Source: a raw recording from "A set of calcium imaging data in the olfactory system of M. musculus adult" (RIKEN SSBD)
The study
In vivo two-photon GCaMP imaging of the adult mouse olfactory system (sensory neurons, their axon terminals in glomeruli, mitral/tufted cells), comparing activity during different nasal airflows and odors at several dilutions.

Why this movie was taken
It is one recording of many, not chosen for what it shows. It images mitral/tufted cells in the olfactory bulb (dendrites in glomeruli, inferred) with valeraldehyde 1:10000 under continuous airflow instead of sniff pulses (odor, dilution and airflow inferred from labels); a companion recording uses periodic airflow, one artificial sniff per 0.6 s. The GCaMP variant is not recorded. Both panels show the same 509 x 24 µm strip, 0.66 µm per pixel. Top: gray fluorescence, lightly smoothed. Bottom: dF/F against the mean of 41-46 s, blurred: black no change, red +30%, yellow +80%, white +150% or more, blue -25%, cyan -50%. The 188 frames are 0.106 s apart (each the mean of 3 scans), from 41.0 to 60.8 s of a 315 s recording. Stimulus times are not recorded; the first of six odor presentations is estimated at about 48 s, and the odor may be pulsed. Motion and bleaching are uncorrected; detector offset is not subtracted. No structures are labelled.

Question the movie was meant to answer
Does fluorescence change in this strip around the estimated odor time under continuous airflow, and if so where, when and in which direction?

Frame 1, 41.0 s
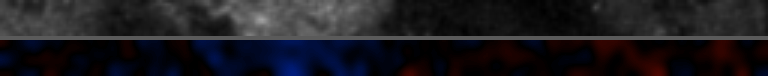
Mitral and tufted cells, the output neurons of the olfactory bulb, are being imaged here, probably through their apical dendrites. Each such dendrite typically ramifies in one glomerulus, where axons of sensory neurons sharing one odorant receptor release glutamate onto it. Depolarisation and spiking admit calcium, which GCaMP reports, while periglomerular and short-axon cells restrain both the terminals and the dendrites. The brightest neuropil patch spans roughly 95-105 µm, large for a single mouse glomerulus (median effective diameter about 78 µm, PMC12686850) but plausible for one. A dimmer patch lies on either side, one beyond a wide dark gap that may be interglomerular tissue or a vessel, but resting brightness also depends on expression and focus, so it does not rank activity.

Inhalation normally delivers odor in pulses and also stimulates airflow-sensitive sensory neurons (PMC8007577), giving these cells a rhythm. Continuous flow removes that pacing, so the test is whether valeraldehyde alone excites or suppresses them.

About 7 s before the estimated odor, the cells are close to steady. The brightest patch sits about 4% below its 41–46 s mean, nowhere much more than 10%, while the dim neuropil across the gap is 2-3% above its own. This may be spontaneous calcium fluctuation or noise; one frame cannot separate them.

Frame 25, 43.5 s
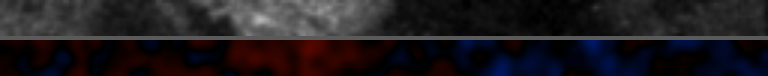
The mitral and tufted cells show no sustained change before the estimated odor. The glomerulus-like bright patch moves from about 4% below its mean to 5% above it, but the sign flips several times on the way, sometimes within about 0.4 s, and never by more than about 7%. Its dendritic texture keeps its place, so the tissue is not sliding sideways.

The neuropil across the gap often leans the opposite way, but only by 2-3%, and the near-side patch goes its own way, reaching about 6% above its mean near 42.1 s while the bright patch is slightly low. Mutual inhibition between glomeruli could in principle do this, but the dark gap, which has little visible labelled neuropil, joins in weakly. Movement in depth is another candidate, though the fine processes beside the bright patch stay equally sharp whether it is high or low. Small, independent calcium fluctuations in each glomerulus fit at least as well. A convincing odor response must outlast or exceed this flicker and stay confined to neuropil.

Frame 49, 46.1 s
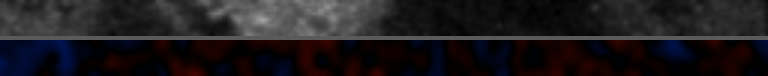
The mitral and tufted cells remain in their pre-odor state, with no glomerulus entering a lasting rise or fall. The bright glomerulus-like neuropil dips to about 12% below its mean at 44.1 s, the deepest excursion so far, recovers within 0.3 s, reaches 5-7% above at 44.7-44.9 s, falls to about 4% below by 45.2 s and is at the mean at 46.1 s. A fast GCaMP variant could follow calcium changes of this size and speed, so the flicker need not be movement.

The opposition noted at 43.5 s is not a fixed pairing. At 44.8 s the neuropil across the gap is level or slightly up with the bright patch, while the dim patch on the near side is about 6% low. This weakens the idea of steady mutual inhibition between them. It also differs from the recording of this strip under periodic airflow, where all patches swing together every 0.6 s, the bright one by about 15-20% each way. Without sniff pulses that shared drive is missing, and the glomeruli fluctuate weakly and largely independently.

The baseline window has now ended, so a sustained departure from here would be a real shift from this resting level.

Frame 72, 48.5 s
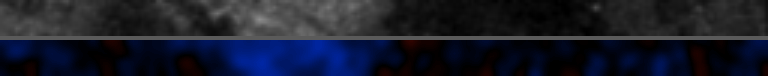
The mitral and tufted cells of the bright glomerulus may be starting to be suppressed, close to the estimated odor time. Their neuropil is about 6% above its mean at 47.7 s, falls 4% below it by 48.1 s and reaches about 11% below at 48.5 s, 15% at its lowest points. The drop fills nearly the whole patch and largely respects its border. The dim neuropil on either side is only 1-3% low, and the gap shows no matching drop.

If real, the fall means less resting calcium, hence less tonic firing or dendritic depolarisation. Valeraldehyde acting on other glomeruli could recruit periglomerular and short-axon cells that inhibit these dendrites, although no excited glomerulus is visible in this strip. A fall over about 0.8 s is compatible with GCaMP losing calcium.

The dip at 44.1 s was just as deep, though, and reversed within 0.3 s. The brightest spot has also faded, as it would if these dendrites held less calcium; a focus shift could do this too. Persistence beyond the earlier sub-second reversals would favor inhibition.

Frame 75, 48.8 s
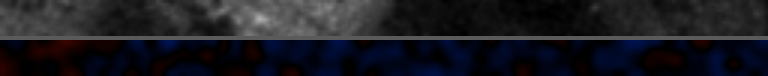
The mitral and tufted cells of the bright glomerulus do not hold the possible suppression. Their neuropil climbs from about 11% below its mean at 48.5 s to only patchily low at 48.7 s, and lies within 2% of the mean by 48.8 s. The fall I read at 48.5 s as a possible start of inhibition therefore now looks like another of the sub-second dips seen before the estimated odor time.

The brightest dendritic spot regains its contrast as the patch recovers, which suits calcium returning to the dendrites in the focal plane, or the tissue returning to it. Either way, a brief inhibition followed by renewed firing is not excluded, since GCaMP rises faster than it decays.

The dim neuropil at the near end turns slightly positive only at 48.8 s, within its usual flicker. No glomerulus yet shows a lasting response, either because odor has not arrived or because these cells respond weakly to it.

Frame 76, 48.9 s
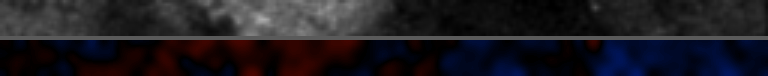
The mitral and tufted cells still show no response that can be assigned to odor. The bright glomerulus has gone from about 11% below its mean at 48.5 s to about 3% above it at 48.9 s, with the last 5% taking about 0.1 s. Mitral cells can fire a rebound after inhibition, and GCaMP can rise this fast, so a brief burst of calcium entry is possible, but the gain stays within the pre-odor range.

The rise is shallow and spreads weakly across the darker cleft, while the near-side patch and the far edge of the bright patch stay near their means, so nothing marks it as a response of one glomerulus. The neuropil across the gap dips 4-6% at the same moment, slightly beyond its earlier range, with part of the gap following by less. That echoes the weak opposition seen before the odor; lateral inhibition and slight tissue movement could each produce it, and one frame does not decide. Only a rise that persists would suggest excitation.

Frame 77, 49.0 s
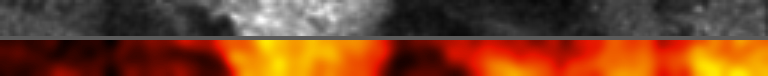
Mitral and tufted cells of at least two glomeruli are now probably being strongly excited, in the first change well outside the flicker. Within one 0.1 s step, the bright glomerulus rises from modestly above its mean to about 60-80% above it, and the neuropil across the gap from slightly below to roughly 40-80% above. Both gain dendritic contrast in place and now move together, so a focus shift explains this poorly. The near-side patch and part of the dark gap rise only slightly, which argues against a general brightness jump.

Valeraldehyde has probably reached sensory neurons whose glutamate drives these dendrites to depolarise and admit calcium, while the near-side glomerulus receives weaker input or more inhibition. The near-simultaneous start suggests shared odor onset, though stimulus time is unrecorded and only one frame shows it.

The gap is not all unlabelled, as I had assumed: its far part rises too and probably holds dim or out-of-focus dendrites.

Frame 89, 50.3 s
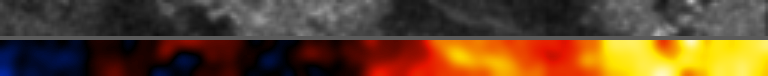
The mitral and tufted cells' excitation is confirmed and involves all three patches to different degrees. The bright glomerulus peaks about 130% above its mean near 49.3 s, sags to about 45% at 49.6 s, rises again to 120% near 49.9 s, then falls to its mean by 50.3 s. The neuropil across the gap stays around or beyond 150% until 50.1 s, yet it has the same two peaks, with a sag of roughly 30% between them, and is still nearly 90% up at 50.3 s. The near-side patch rises about 50% and then 33% at the same times, far outside its flicker, and ends slightly low.

Two peaks about 0.6 s apart shared by all patches point to a common input arriving twice, probably pulsed odor. Airflow pacing is less likely, because no such rhythm was evident before odor. The patches differ in strength, as expected if their receptors differ in sensitivity to valeraldehyde or receive different periglomerular inhibition, and the weakest responder loses its signal first. Part of the far patch's remaining calcium is simply what is left of a much larger relative rise.

A thin process now stands out in the gap and stays elevated, probably an active mitral or tufted dendrite.

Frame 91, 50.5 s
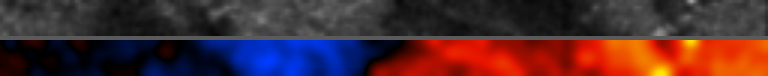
The mitral and tufted cells of the bright glomerulus pass from excitation to a possible undershoot, while those across the gap are losing calcium but remain active. The bright neuropil slides from about its mean at 50.3 s to 15% below it at 50.5 s, 20-25% at its lowest points. The far neuropil relaxes from nearly 90% to about 42% above its mean, and the thin process in the gap fades with it, as expected if odor drive has weakened or ended and calcium is being cleared.

The near-end neuropil recovers slightly toward its mean as the others fall, so a uniform brightness loss is unlikely. Feedback inhibition from periglomerular cells, or afterhyperpolarisation following the burst, could push firing in the bright glomerulus below its resting rate. The undershoot is only a little deeper than the dips at 44.1 and 48.5 s, so it must persist to count as suppression.

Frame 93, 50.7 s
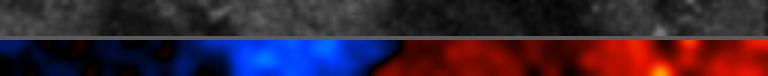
The mitral and tufted cells of the bright glomerulus sink further below rest, so suppression after their excitation is now more likely. Their neuropil deepens from about 15% to 23% below its mean, about 30% at its lowest points and twice the depth of any pre-odor dip. The loss is steady over 0.2 s and stops at the patch's border with the gap. Periglomerular inhibition or afterhyperpolarisation could be cutting the tonic firing that sustains resting calcium.

The dendrites across the gap keep clearing calcium, falling to about 20-25% above their mean, with one small spot still highest, perhaps a dendrite with stronger or slower calcium. The thin process in the gap fades too. This is a decay towards rest rather than inhibition below it, so the two glomeruli differ in how their response ends.

The near-side patch dips slightly at 50.6 s and partly recovers, which argues against uniform dimming. The brightest dendritic spot has largely vanished, while the fine processes just beside the patch remain sharp. A general loss of focus should blur both, so falling calcium in these dendrites is the better reading.

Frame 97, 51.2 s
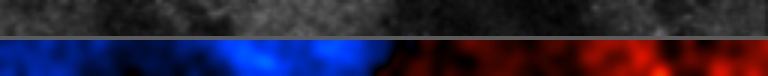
The mitral and tufted cells of the bright glomerulus now hold their undershoot instead of rebounding, which strengthens the case for real suppression after excitation. Their neuropil reaches its lowest level, about 26% below its mean, near 50.8-51.0 s and has eased only to about 21% by 51.2 s. It has stayed clearly low for roughly 0.7 s without reversing, unlike the earlier dips, and the processes beside the patch keep their contrast. Lasting periglomerular inhibition or afterhyperpolarisation could keep tonic firing, and so resting calcium, down.

The dendrites across the gap keep clearing calcium, more slowly now, to about 15-20% above their mean. Their hottest spot fades towards its neighbours and the gap nears baseline, as expected once odor drive has waned.

The near-end neuropil slips from near its mean to about 12% below it, mainly after 50.8 s and somewhat beyond its pre-odor dips of about 8%. Short-axon cells, which link glomeruli and can inhibit output neurons in others (PMC6565375), might be spreading inhibition there, or this patch may have its own weaker undershoot after its own weaker response.

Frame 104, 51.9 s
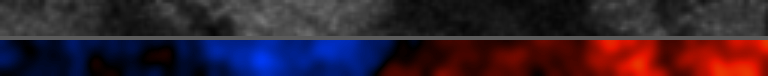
The mitral and tufted cells of the bright glomerulus stay suppressed, but the suppression is slowly easing. Their neuropil has been below its mean for about 1.5 s and climbs only from about 21% to 15% below. This slow recovery fits fading periglomerular inhibition or afterhyperpolarisation better than the earlier sub-second flicker.

The dendrites across the gap stop clearing calcium. They bottom out at about 11-15% above their mean near 51.3 s, then edge up to about 25%, first at the far end and by 51.9 s across most of the patch. My reading of a simple decay towards rest therefore looks incomplete: lingering odor or weak renewed firing could be sustaining calcium, although the gain is small.

The near-end neuropil stays about 7-12% low until 51.6 s, then touches its mean at 51.7 s. Its slip therefore lasted only about 0.6 s, either a short undershoot of its own or brief inhibition spreading from its neighbours.

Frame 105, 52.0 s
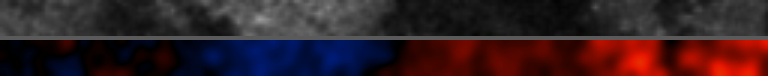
The mitral and tufted cells of the bright glomerulus move closer to rest, from about 15% below their mean to 7% below. The small dendritic spot that was lowest at 51.9 s no longer stands out from its neighbours. Waning periglomerular inhibition or afterhyperpolarisation would let tonic firing, and with it resting calcium, return.

One 0.1 s step is fast compared with the slow easing since 51.0 s, however. The brightest dendritic spot also regains contrast, as it did at 48.8 s, and the near-end neuropil edges up to patchily around its mean. The gain is no larger than the pre-odor flicker, so a brief calcium fluctuation or slight movement riding on the recovery could explain it, and the end of suppression is not yet established.

The dendrites across the gap barely change, staying about 20% above their mean. Their calcium is still not clearing, which fits lingering odor drive or weak continued firing.

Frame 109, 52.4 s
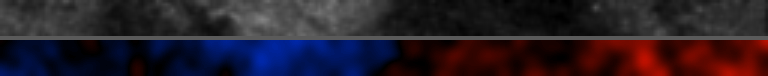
The mitral and tufted cells of the bright glomerulus remain below rest: the step towards the mean at 52.0 s does not hold. Their neuropil falls back from about 7% to 11% below its mean, mostly by 52.2 s, and then stays there. The jump was therefore flicker on top of an undershoot now about 2 s old, still consistent with outlasting periglomerular inhibition or reduced tonic firing.

The dendrites across the gap hold near 18% above their mean until 52.3 s, then ease to about 12%, with their hottest spot fading. Calcium may be clearing again as residual odor drive wanes, but most of this loss comes in a single 0.1 s step.

The near-end neuropil and the gap also slip by 2-3%, within their usual flicker and so weak evidence for new inhibition. The opposite signs of the two responding glomeruli nevertheless persist.

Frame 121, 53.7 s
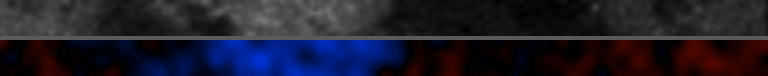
The mitral and tufted cells of the bright glomerulus are still suppressed more than 3 s after their excitation ended. Their neuropil stays mostly 9-12% below its mean, eases to about 6% at 53.4-53.5 s, then returns to about 13% below by 53.7 s, so the recovery seen around 52 s is slow and uneven. An afterhyperpolarisation alone would probably be fading by now; continuing inhibition from periglomerular or short-axon cells fits better, with slow drift as an alternative. Uniform bleaching does not fit, because the near-end neuropil keeps reaching its mean.

The dendrites across the gap fluctuate around 8-15% above their mean until 53.5 s, then drop to about 5%. They are probably approaching resting calcium as residual drive wanes, but the last step needs to persist.

That step lowers both responding glomeruli while the near-end neuropil rises from about 8% below its mean to around it. All three changes lie within the pre-odor flicker, so they are not evidence of renewed inhibition.

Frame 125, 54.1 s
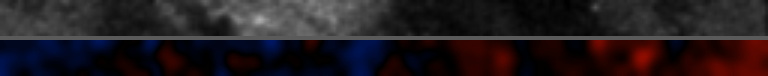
The mitral and tufted cells of the bright glomerulus abruptly come close to rest, after about 3.5 s of undershoot. Their neuropil eases only from about 13% to 11% below its mean by 54.0 s, then most of it reaches within 2% of the mean in one 0.1 s step, while its edge by the gap stays low. Inhibition may be lifting, or fresh receptor input may be depolarising these dendrites. The brightest dendritic spot sharpens too, as in the jump at 52.0 s, which did not last.

The dendrites across the gap stay about 3-9% above their mean until 53.9 s, then rise to about 11% at 54.0 s and are near 8% at 54.1 s. The low level at 53.7 s was therefore not a settled return to rest. Weak renewed drive could explain this, but the change is within the usual flicker, and the near-end neuropil stays only 3-4% below its mean. A second response needs a larger or lasting rise.

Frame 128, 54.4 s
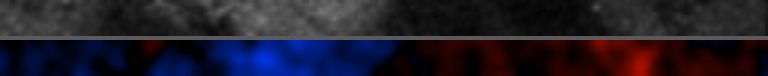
The mitral and tufted cells of the bright glomerulus do not keep the near-rest level they reached at 54.1 s. Their neuropil holds at its mean for only one more frame, drops to about 5% below it at 54.3 s, and is about 11% below by 54.4 s, deeper around the brightest dendritic spot. The jump was therefore not a lasting lifting of inhibition or a second odor response. The spot loses contrast as the signal falls, which suits dendrites in the focal plane briefly gaining and losing calcium, so inhibition may have been relieved for a few tenths of a second; a local movement could look similar.

The dendrites across the gap stay roughly 5-12% above their mean, one spot reaching about 20%, while their far end eases towards baseline. This fits weak residual drive or slow drift. The near-end neuropil touches its mean at 54.3 s and slips again, so the drop is not uniform dimming.

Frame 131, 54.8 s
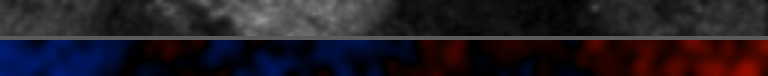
The mitral and tufted cells of the bright glomerulus return close to rest again, but in a way that looks like the brief excursion at 54.1 s. Their neuropil first dips to about 15% below its mean at 54.6 s, then climbs through 10% to only 3% low at 54.8 s. The brightest dendritic spot sharpens with it, while the near-end neuropil sinks to about 8% below its mean. The two patches have varied largely independently, so this contrast need not mean that one inhibits the other. Waning inhibition may contribute, but the level must hold to show it.

The dendrites across the gap change internally: their far end rises from near baseline to about 10% above its mean, mostly by 54.6 s, while the earlier hottest spot fades. Different dendrites, or a second glomerulus there, may receive weak drive, but the gain is within the flicker range and does not establish a new odor response.

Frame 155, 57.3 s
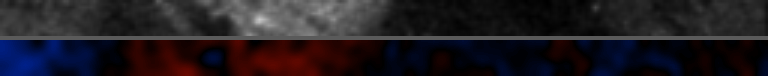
The mitral and tufted cells of both responding glomeruli end their lasting departures and return to fluctuating around rest, about 7 s after excitation ended in the bright one. Its neuropil is still about 8% below its mean at 55.2 s, slightly exceeds the mean by 55.6-55.8 s, dips to about 10% below at 56.4 s, then ends about 6% above. Waning inhibition would let tonic firing and resting calcium recover, with fluctuations of the size seen before odor on top; the brightest dendritic spot sharpens at the high points.

The dendrites across the gap rise to about 18% above their mean at their far end at 55.2 s, but are close to baseline by 56.0 s and, after a gain of about 6% at 56.5 s, again at 57.3 s. The far-end rise noted at 54.8 s was therefore transient, and residual drive has probably waned.

The near-end neuropil reaches slightly above its mean at 55.4 s, sinks to 8% below along with the bright patch near 56.3 s, then is about 7% low as the bright patch rises at 57.3 s. The two follow no fixed relation, so no second odor response or steady mutual inhibition is evident.

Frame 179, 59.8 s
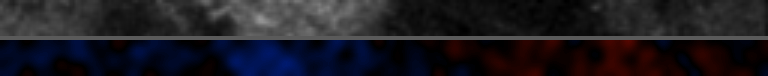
The mitral and tufted cells fluctuate near rest without a second odor response. The bright glomerulus swings from about 6% above its mean to 9% below by 57.5 s, to 10% below at 58.6 s, about 2% above at 59.0 s, and ends about 5% below. Its brightest dendritic spot sharpens at the high points and fades at the low ones, as it would with changing calcium in those dendrites or with local movement.

The bright glomerulus is nevertheless low more often than high, averaging about 4% below its mean, so my 57.3 s reading that its lasting departure had ended was a little too firm. Weak residual inhibition could bias it downward, as could slow drift or bleaching; the near-end neuropil is also about 3% low on average.

The dendrites across the gap rise about 5% at 57.6 s, lie near baseline through 59.4 s, then rise similarly by 59.8 s. Nothing approaches the excitation at 49-50 s, so renewed receptor drive is not needed to explain these small gains.

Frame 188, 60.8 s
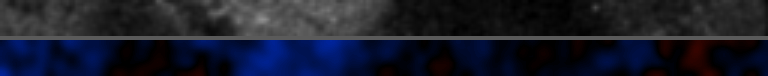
The mitral and tufted cells end this stretch without a second odor response, the bright glomerulus still slightly below its pre-odor level. Its neuropil eases to about 3% below its mean at 60.1 s, then wavers between 4% and 9% below until 60.8 s. Weak residual inhibition is possible, but the near-end neuropil, which was excited less, is also about 5-7% low, which suits bleaching or slow drift at least as well.

The dendrites across the gap lose their small gain by 60.1 s and then vary patchily around rest, so that rise was flicker.

Across the movie, the clear response under continuous airflow remains one excitation near 49-50 s, strong in two glomeruli and weaker in the near-side patch. Suppression follows in the bright one, while the far one returns towards rest from above. Linking it to valeraldehyde rests on estimated timing and a single presentation.

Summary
Mitral and tufted cells receive glutamate from sensory axons in glomeruli, while periglomerular and short-axon cells inhibit both partners. GCaMP reports the resulting calcium, here probably in apical dendrites. Until 48.9 s the neuropil only flickered, within about 12% of its mean. The patches fluctuated largely independently and without the shared 0.6 s swings seen in this strip under periodic airflow, as expected if continuous flow removes the sniff-paced drive.

At 49.0 s all three glomerulus-like patches began to brighten within one 0.1 s frame. The bright one reached about 130% above its mean, sagged to 45%, rose again to 120% near 49.9 s and was back at its mean by 50.3 s. The patch across the gap reached at least 150%, where the display saturates, with the same two peaks. The near-side patch rose about 50%, then 33%.

The bright patch then fell to about 26% below its mean by 50.8-51.0 s and recovered unevenly until about 55.5 s, while the far patch stayed raised, from about 20% at 51 s to 8% near 55 s. At 51.0 s the bright patch's own dendritic texture has faded, but processes right beside it stay sharp, so a general loss of focus does not explain the undershoot; reduced calcium does. Later signals fluctuated near or slightly below rest, without a second response.

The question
Answered for this presentation. Fluorescence rises about 1 s after the estimated odor time, from 49.0 s, strongly in the bright glomerulus and in the neuropil across the gap, and more weakly but clearly in the near-end patch, far beyond the earlier flicker. The directions then diverge for about 5 s, with the bright patch low and the far patch high. Both the rise and the undershoot are well supported; inhibition as the cause of the undershoot is inferred. The periodic-airflow recording shows a similar rise and the same directions afterwards, with the after-effects smaller and shorter and the near-end response about twice as large. The last few percent of decrease, shared with the near end, may be drift or bleaching. One presentation, unrecorded stimulus times and no airflow-only control leave attribution to valeraldehyde probable, not shown.

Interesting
1. The two strong glomeruli end their responses differently, one undershooting and one staying raised for seconds. Their signals fall at fairly similar rates (time constants about 0.2 and 0.3 s), so the main difference is the level they settle to. Local inhibition, afterhyperpolarisation or lasting receptor input may set it. I am fairly sure of the difference, less of its cause. Repeated presentations with a calcium-independent reference fluorophore, then local GABA receptor block, would test this.

2. The excitation has two peaks about 0.6 s apart in every patch despite continuous airflow. A common input arriving twice, probably pulsed odor, fits best: no comparable rhythm precedes it. My confidence is moderate, since shared inhibitory sag is not excluded. Recording odor concentration and respiration, and imaging sensory terminals under the same flow, would separate these.

3. A thin process in the dark gap rises at 49.0 s and fades by about 51 s, closely following the far glomerulus. It may be a mitral or tufted dendrite belonging to it, which I hold with low to moderate confidence because the bright glomerulus follows a similar course during the peaks. A z-stack tracing it to its soma and glomerulus, with trial-by-trial correlation, would test this.

